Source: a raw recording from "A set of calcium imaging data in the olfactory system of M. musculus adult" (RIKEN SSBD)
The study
In vivo two-photon GCaMP imaging of the adult mouse olfactory system (sensory neurons, their axon terminals in glomeruli, mitral/tufted cells), comparing activity during nasal airflow and during odors at several dilutions.

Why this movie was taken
It is one trial of a concentration series with valeraldehyde, benzaldehyde (1:900 and 1:100 trials are listed for each) and a blank. The mouse is living and tracheotomized, with artificial sniffing, one cycle per 0.6 s (inferred). GCaMP3 reports calcium in mitral/tufted cells, probably their dendrites in glomeruli (inferred). The label "Var900" is read as valeraldehyde 1:900. Both panels show the same 509 x 24 µm strip (0.66 µm per pixel, enlarged 3x). Top, gray: fluorescence. Bottom: dF/F against the mean of 48-53 s; black no change, red +30%, yellow +80%, white +150% or more, blue -25%, cyan -50%. Frames are 0.106 s apart, each the mean of 3 scans, covering 48.0-69.8 s of a 73 s recording. Stimulus times are not recorded; onset near 55 s is inferred from sampled trials of the series, and the end is unknown. There is no motion or bleaching correction; the detector offset is not subtracted, and the dF/F is blurred (4 µm).

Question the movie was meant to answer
Does fluorescence change along the strip around the presumed odor time, and if so where, when, in which direction, and with any relation to the sniff cycle?

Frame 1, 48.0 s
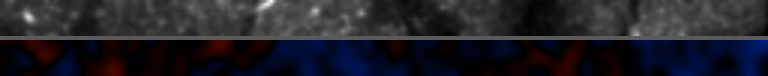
The strip crosses the surface of a living mouse's olfactory bulb, where sensory axons sharing one odorant receptor converge on a glomerulus and release glutamate onto the tufted dendrites of mitral and tufted cells. Those cells carry the output to cortex, while local interneurons restrain them within and between glomeruli. GCaMP3 reports calcium entering the mitral/tufted cells as they depolarize and fire, so it follows spiking with a lag and blurs fast events. Because the tracheotomy separates breathing from nasal airflow, artificial sniffs pace the sensory input, and airflow alone can drive some sensory neurons, as other work has shown. A dilute aldehyde, probably valeraldehyde, will test which glomeruli are excited or suppressed beyond that rhythm.

For now the mitral/tufted cells are in their pre-odor state. Their resting fluorescence forms granular patches, probably dendritic neuropil of several glomeruli, separated by dim gaps that may be blood vessels or unlabelled tissue, and a few compact bright spots could be thick dendrites or somata. Calcium lies close to baseline: small rises and dips are mixed along the strip, with a broader slight dip in the large patch at one end. That dip could be a sniff-phase trough, spontaneous fluctuation or noise; one frame cannot separate these.

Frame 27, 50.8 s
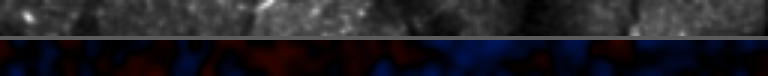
The mitral/tufted cells are still in their pre-odor state, and their calcium is already paced by a regular rhythm rather than drifting. The brightest central patch rises five times, near 48.2, 48.9, 49.4, 50.0 and 50.7 s, each time to about 7-11% above baseline, and falls 5-11% below it in between. The neuropil toward the compact bright spot moves with it at smaller amplitude, and the tissue around the spot hardly moves. The highs are 0.6 s apart, which matches the inferred artificial sniff, so each puff of air probably makes sensory axons release glutamate. In rats, imposed nasal airflow alone also gives mitral/tufted cells a breathing-like rhythm (PMC3027679).

The large patch at the far end joins only irregularly, clearly near 50.0 s, so its receptor type probably receives little airflow drive and its slow wandering has another source. The bright structures hold their places, so sideways movement does not produce the rhythm.

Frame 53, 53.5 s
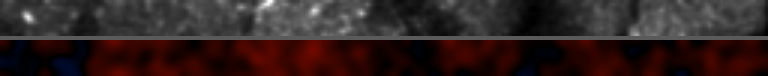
The mitral/tufted cells keep following the sniff-like rhythm before the presumed odor. In the brightest central patch calcium peaks near 51.2, 51.8, 52.3, 53.0 and 53.6 s, so every 0.6 s cycle brings a rise. Most rises reach 7-9% above baseline and the one at 53.0 s about 15%; the troughs lie 7-12% below. The steady spacing makes spontaneous fluctuation an unlikely source and favors airflow-driven glutamate release.

The dimmer patch between the dark gaps pulses at the same period with about half the amplitude, and slightly early: it is already up at 51.7 s and already down at 52.6 s, when the central patch is near baseline. Averaged over the pre-odor period its lead is about 0.06 s, so its sensory axons or local circuit probably respond earlier in each sniff. The far end patch joins the 53.0 s rise strongly but not most others, so its coupling varies. The tissue around the compact bright spot swings only about 2%.

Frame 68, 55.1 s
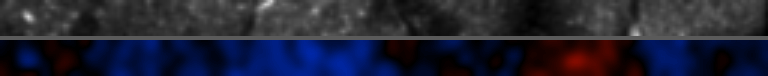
The mitral/tufted cells still follow the sniff-like rhythm, and one small patch has now begun to break away from it. In the brightest central patch calcium falls 12% below baseline at 53.9 s, rises 12% above it at 54.2 s, dips at 54.5 s, rises about 9% at 54.8 s and is about 12% below now, so 0.6 s pacing continues. The patch between the dark gaps rises with it, slightly ahead.

Now the small dim patch beside the far end patch is about 8% above baseline, locally up to 15%, at a moment when its own airflow rhythm should be near a trough and its neighbors are dipping. The rise is small but runs against that patch's usual sniff phase. It could be the first odor-driven excitation there, although one frame of noise over a low baseline could also produce it. The dips elsewhere are no deeper than earlier sniff troughs, so lateral inhibition need not be invoked.

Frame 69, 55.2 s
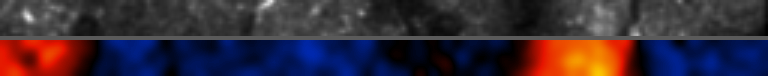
Two glomerular patches are now being strongly excited, almost certainly by the arriving odor. In about 0.1 s, mitral/tufted calcium in the small patch beside the far end patch climbs from about 8% to 50% above baseline, and the tissue around the compact bright spot jumps from baseline to about 25%. Both far exceed every earlier swing, and the second hardly joined the airflow rhythm, so a sniff-phase difference alone no longer explains them. Probably their sensory axons carry receptors that bind the aldehyde and release glutamate together. The small patch leads by up to a frame, perhaps through stronger input.

Its response stops at the narrow dark gap, beyond which the end patch stays slightly below baseline, as expected for separate glomeruli. The compact bright spot itself changes less than the tissue around it, so it may be a structure with high resting fluorescence. The central patch remains about 10% low, no lower than in its sniff troughs, so lateral inhibition is not required.

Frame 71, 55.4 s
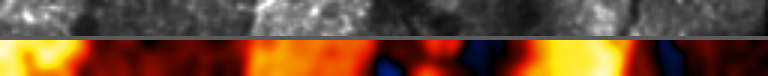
Odor excitation has recruited a third glomerular territory, and all three probably respond within one sniff. Mitral/tufted calcium in the brightest central patch swings from about 10% below baseline to about 25% above it by 55.3 s and 50% by 55.4 s, more than three times its earlier rhythmic peaks. It starts about 0.1 s after the compact-spot patch and up to 0.2 s after the small patch near the far end. Weaker receptor binding, slower sensory input or early inhibition could cause this delay. The first two patches now reach about 90-100%, and the small one is already slowing.

The neuropil between the compact-spot and central patches rises only to about 11%, while the far end patch just returns to baseline. These small rises come about 0.6 s after the 54.8 s high, so airflow-paced input probably explains them. The central patch's preceding dip looks like a sniff trough rather than lateral inhibition. Sharp edges at both strong patches again suggest separate glomerular inputs.

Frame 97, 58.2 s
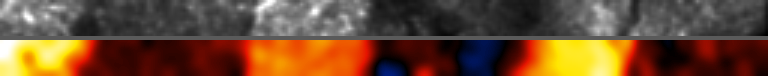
Odor excitation is now sustained in the three strong glomerular territories, with each sniff riding on it, while a weaker, wider recruitment comes and largely goes. By 55.8 s mitral/tufted calcium averages about 120% above baseline in the compact-spot patch, 115% in the small patch and 93% in the central patch. The central patch swings by about 20% either side of its raised level every 0.6 s, the compact-spot patch by about 15% and the small patch by less, so repeated receptor input probably refreshes the response.

The intermediate neuropil and far end patch join about one sniff later, from 55.7 s, reach 55-60% by 56.0-56.6 s and sink toward 10% by now. Weaker receptor binding could delay them, and adaptation or inhibition could end them early.

The patch between the dark gaps loses its airflow pulses and sits a few percent low. A blank trial keeps that rhythm, so odor-evoked inhibition there is plausible. Dim tissue beside it rises about 15%, but does so in the blank as well, so that change follows the delivery switch and not the odor.

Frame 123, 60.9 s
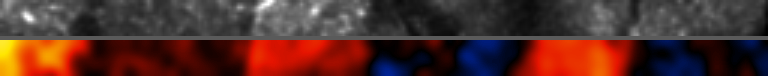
The odor response is slowly weakening in all three strong glomerular territories while each keeps pulsing with the sniff at its own phase. In the central patch the pulse highs decline from about 58% above baseline at 58.9 s to 46% at 60.2 s and 40% at 60.7 s, with troughs of 14-18%, and calcium is falling through 23% now. The small patch's highs ease from about 85% to 69%, and it is in a trough near 37%. The compact-spot patch goes from about 100% to 82%. Receptor adaptation or growing local inhibition could each reduce the response; the central territory loses proportionally most.

Within each cycle the small patch peaks first, the compact-spot patch about 0.1 s later and the central patch nearly 0.2 s after the small one, the same order as at odor onset, so the differences between them are largely timing. The weakly recruited neuropil swings between baseline and 15%, last in the sequence, and the far end patch dips about 8% at 60.6 s. The patch between the gaps stays slightly low and without rhythm.

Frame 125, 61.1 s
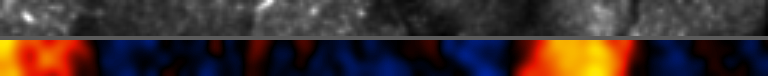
The glomerular territories are moving in opposite directions because they peak at different moments of the sniff, but the central territory is now falling further than its rhythm requires. In about 0.2 s, mitral/tufted calcium in the small patch climbs from 37% to 64% above baseline, its regular pulse, while the central patch drops from about 23% to just below baseline and the weakly recruited neuropil from 8% to slightly below it. The compact-spot patch slips from 53% to 45%. Opposed changes argue against a strip-wide focus shift or bleaching.

A central trough is due about now, but the earlier ones during odor stopped at 14-18% above baseline. Losing that pedestal suggests that odor-driven glutamate input to the central cells is ending, or that inhibition is overtaking it. The sum of about 40% lost since 60.7 s shows that slow GCaMP decay cannot have held the raised level by itself; continued firing did. Delivery may be stopping: in a blank trial from the same mouse, a weak response to the delivery switch also ends at about 61.4 s.

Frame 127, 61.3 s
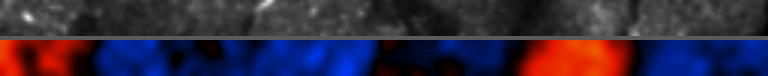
Odor excitation is collapsing in the central and compact-spot territories, which both miss a sniff. Their last highs came near 60.7 s, so another was due about now; instead the central patch sinks to about 15% below baseline and the compact-spot patch drops from 45% to about 20% above it. A sniff trough or a timing offset therefore does not explain the fall. Odor delivery has probably stopped, so sensory axons no longer release enough glutamate to renew mitral/tufted firing and GCaMP3 calcium decays. The weakly recruited neuropil and far end patch dip to about 10% below baseline with them.

The small patch also falls, from 64% to about 36%, but this is the ordinary end of its pulse and it stays well above baseline, so its input may outlast delivery. A central level below baseline already hints at inhibition or adapted axons beyond simple loss of odor, although it is no deeper than some pre-odor troughs. The dim tissue between the gaps hardly changes, which makes a broad focus shift unlikely.

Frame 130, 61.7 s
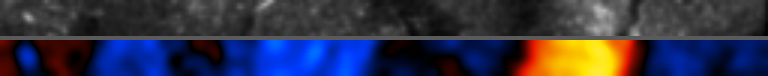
Only the small patch beside the far end patch is still being driven, while the other two strongly excited territories have shut off. Its mitral/tufted calcium climbs from about 36% to 73% above baseline, fastest between 61.4 and 61.5 s. This pulse comes about 0.5 s after the last, and so slightly early for the 0.6 s rhythm; the air that now carries residual odor to its sensory axons may arrive at a different part of the sniff cycle. A high-affinity receptor responding to odor left in the nose or the delivery line would explain why this glomerulus alone continues.

The central patch sinks to about 24% below baseline, twice as deep as its pre-odor troughs, after missing the high due at 61.3 s. Lateral inhibition, post-excitatory suppression or adapted sensory axons are therefore likelier than a sniff trough. The compact-spot patch reaches baseline. The compact spot itself drops about 12% below it, just as odor drive ends, so a tonically active dendrite or soma there may be falling silent too.

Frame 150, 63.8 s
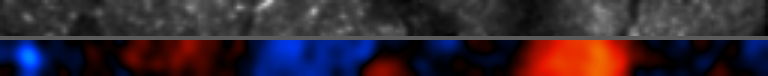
The glomerular territories now separate into lasting excitation and lasting suppression. The central patch's mitral/tufted cells stay about 25% below baseline until 62.9 s, almost without a rhythm, and then show the first weak rises near 63.2 and 63.8 s, reaching about 13% below. Three silent cycles rule out a sniff trough. Other mouse imaging finds that glomeruli excited by odor become suppressed for seconds after it ends (PMC13066794). Interneuron inhibition or adapted axons that no longer pass on the airflow drive would both fit.

The small patch keeps pulsing, with highs near 62.2, 62.8 and 63.3 s of about 90, 80 and 78%, and is near 38% between pulses now. The 0.6 s spacing says that each sniff still drives its axons, probably with lingering odor, and its pulses keep the new phase taken at 61.6 s.

The weakly recruited neuropil climbs from about 14% below baseline to 6% above it. Tissue around the compact spot settles slightly low, and the spot itself stays about 25% low while neighboring fine structures remain sharp, which favors true calcium loss over a focus shift.

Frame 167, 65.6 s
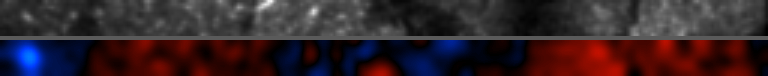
The suppressed central glomerular territory is recovering, and the sniff rhythm shows through as it does. Its mitral/tufted calcium rises from troughs of about 20% below baseline at 64.1 and 64.7 s and 15% at 65.3 s to highs of 9% below at 64.4 s, 2% below at 65.0 s and near baseline now. Highs 0.6 s apart suggest that airflow still drives these cells while inhibition wanes, so complete loss of that drive, which I left open, now looks less likely.

The small patch pulses at the same period, reaching about 67% near 64.0 s, 59% at 64.5 s and 51% at 65.1 s and falling to 16-20% at 64.9 s and now. Its pulses peak 0.1-0.2 s after the central highs, whereas during odor it peaked before the central patch, so its input now arrives at a different sniff phase. The steady loss of height suggests that residual odor is clearing.

The weakly recruited neuropil and far end patch reach about 10-15% above baseline. The compact spot stays about 25% low without the rhythm.

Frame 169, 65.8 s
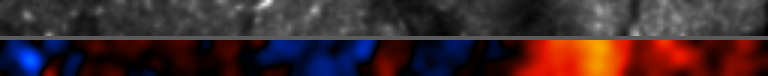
The small patch beside the far end patch is taking another pulse of excitation while the central territory enters the falling part of its sniff cycle. In about 0.2 s the small patch's mitral/tufted calcium climbs from about 16% to 45% above baseline, and the flank next to the dark gap rises with it. This high follows the one at 65.1 s by about 0.6 s, so each sniff probably still drives its sensory axons with lingering odor. It is slightly lower than the last, in line with odor clearing.

The central patch drops from near baseline to about 7% below, and the weakly recruited neuropil loses most of its small rise. The small patch again peaks about 0.2 s after the central high, a delay of roughly a third of a cycle. The far end patch instead rises slightly, to about 16%, so it is not tied to the central highs as I implied. These opposed changes argue against a strip-wide focus shift.

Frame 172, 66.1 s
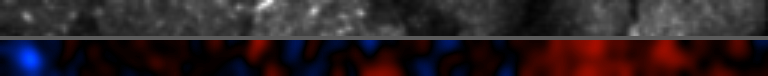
The small patch's pulse of excitation is ending while the central territory recovers, as the two continue at the same sniff period with a fixed offset. In about 0.3 s, mitral/tufted calcium in the small patch falls from 45% to about 13% above baseline, with its flank beside the wide dark gap falling alongside. So fast a fall suggests that glutamate input largely stops between sniffs, leaving calcium to clear from the dendrites.

The central patch is lowest near 65.9 s, about 11% below baseline, then returns to baseline by now, 0.5-0.6 s after its last high. Its trough is shallower than those at 64-65 s, so inhibition still seems to be waning. The weakly recruited neuropil dips and recovers with it, while the far end patch sags to about 7% above baseline. The compact spot remains about 20% low without following this rhythm.

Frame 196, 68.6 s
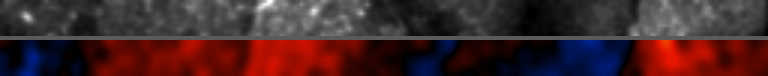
The small patch beside the far end patch now loses its odor-driven pulses one by one, while the central territory regains its airflow rhythm. Mitral/tufted calcium in the small patch peaks at about 33% above baseline at 66.3 s, 24% at 66.9 s and 14% at 67.6 s, barely reaches baseline at 68.1 s and is about 7% low now. The regular 0.6 s spacing with shrinking height fits residual odor being washed away sniff by sniff. The present low level could be the start of after-suppression.

The central patch swings from about 11% below baseline at 66.5 s and 10% below at 67.7 s to 18% above it now, slightly above its largest pre-odor high, so its suppression has largely lifted. The weakly recruited neuropil follows. The far end patch stays raised, reaching about 20%, perhaps released from inhibition, though slow focus drift is possible.

The compact spot recovers from about 20% to 8% low, which bleaching would not do and which fits calcium slowly returning after suppression.

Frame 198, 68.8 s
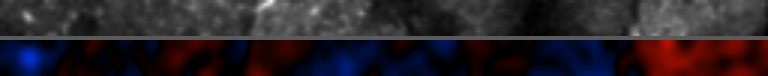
The central territory's mitral/tufted cells are in the falling half of a sniff cycle, now without a pulse from the small patch. In about 0.2 s, central calcium drops from about 18% above baseline to near baseline, slightly above it on the side facing the weakly recruited neuropil and slightly below it on the other. That neuropil falls from 14% to about 2% with it. Airflow-driven glutamate release has probably paused, letting calcium clear.

The small patch, which earlier pulsed during such falls, stays about 5% low. This suggests that those pulses needed odor rather than airflow alone, although 0.2 s is a short test. The far end patch eases only to about 12%, so a slower elevation, from drift or released inhibition, seems to underlie its fluctuations.

The compact spot dips from about 8% to 13% below baseline and so now shares a small part of the fall.

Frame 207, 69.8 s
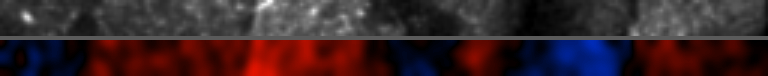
The mitral/tufted cells have largely returned to their airflow rhythm, and the small patch remains suppressed. Central calcium is slightly below baseline near 68.9 s, rises about 13% by 69.2 s, dips to about 5% low at 69.5 s and is up at 16% now. With the 68.6 s high, this gives three peaks about 0.6 s apart, matching the inferred sniff and slightly above most pre-odor highs. The weakly recruited neuropil follows, while the patch between the dark gaps rises at 69.1 and 69.6 s, before the central patch, so its small lead and its airflow pulses are both back.

The small patch stays about 11% low and nearly flat through these cycles, although it pulsed weakly with the sniff before odor. Losing that rhythm as well points to inhibition or adapted sensory axons after strong excitation; drift could lower the level but would not remove the pulses.

The far end patch falls from about 16% to near baseline between 69.2 and 69.4 s and regains only about 7%, so the slow elevation is fading. The compact spot is within about 5% of baseline, its suppression nearly over.

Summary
Sensory axons release glutamate onto mitral/tufted dendrites in glomeruli, and interneurons restrain these output cells; GCaMP3 reports the resulting calcium with a lag. From 48 to 55 s, mitral/tufted calcium swings about 10% around baseline every 0.6 s, strongest centrally and nearly absent around the compact bright spot. At 55.1-55.4 s three territories are strongly excited in sequence: the small patch beside the far end patch, the compact-spot patch, then the central patch. They average about 90-120% above baseline by 55.8 s. The intermediate neuropil and far end patch join one sniff later and reach 55-60% briefly, while the patch between the dark gaps loses its airflow pulses. The responses weaken slowly, still pulsing with the sniff, until two of the three collapse together at about 61.1-61.6 s. The central patch stays about 25% below baseline to 62.9 s and recovers by about 65.6 s. The small patch keeps pulsing, ever more weakly, until about 67.6 s, then turns slightly suppressed. By 69.8 s the central territory again follows its airflow rhythm.

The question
The movie answers most of it. Fluorescence changes at the presumed odor time: excitation starts at 55.1-55.2 s in separate patches with sharp borders (compare 48.0 with 55.2 s) and persists for seconds. Direction differs by place: at 61.7 s the central patch is suppressed while the small patch is excited, and at 69.8 s the reverse. The relation to a 0.6 s cycle is strong, with a central high in every pre-odor cycle, pulses riding on the odor response, and the rhythm returning afterwards; that this cycle is the sniff remains inferred. A blank trial from the same mouse lacks the strong excitation in the small and central patches and the later suppression. It does show a rise of nearly 20% in the compact-spot patch, and about 10% in the intermediate neuropil, starting at 55.5-56.2 s and ending in the compact-spot patch at about 61.5 s. Delivery therefore probably lasts about 6 s, and part of those two responses is not specific to the odor. One trial per condition leaves reproducibility open.

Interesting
1. Excitation gives way to suppression at different times: centrally from about 61.3 s, in the small patch only after about 68 s, once its own pulses have died away. The compact spot dims at about 61.5 s and slowly recovers while neighboring fine structures stay sharp, so focus is an unlikely cause. Post-odor suppression of excited glomeruli is known in mice (PMC13066794). I am fairly sure of the central suppression, unsure of its cause. Imaging axon terminals alongside mitral/tufted cells, or blocking GABA receptors, would separate inhibition from adapted axons.

2. The small patch changes its sniff phase when delivery ends. During odor it peaks nearly 0.2 s before the central patch; from 61.6 s its pulses come about 0.2 s earlier in the cycle than before, which places them 0.1-0.2 s after the central highs once those return. A similar jump appears in the benzaldehyde 1:100 trial. Residual odor may reach the receptors on a different part of the airflow cycle. Confidence is good for the shift, low for its cause. Recording airflow and changing sniff rate would test it.

3. Airflow and odor sensitivity appear separable: the compact-spot territory hardly joins the airflow rhythm yet responds strongly to odor, the central territory does both, and the patch between the gaps follows airflow but falls silent during odor. Receptor mechanosensitivity, affinity and lateral inhibition could differ. Confidence is moderate. Varying airflow and concentration independently would test this.

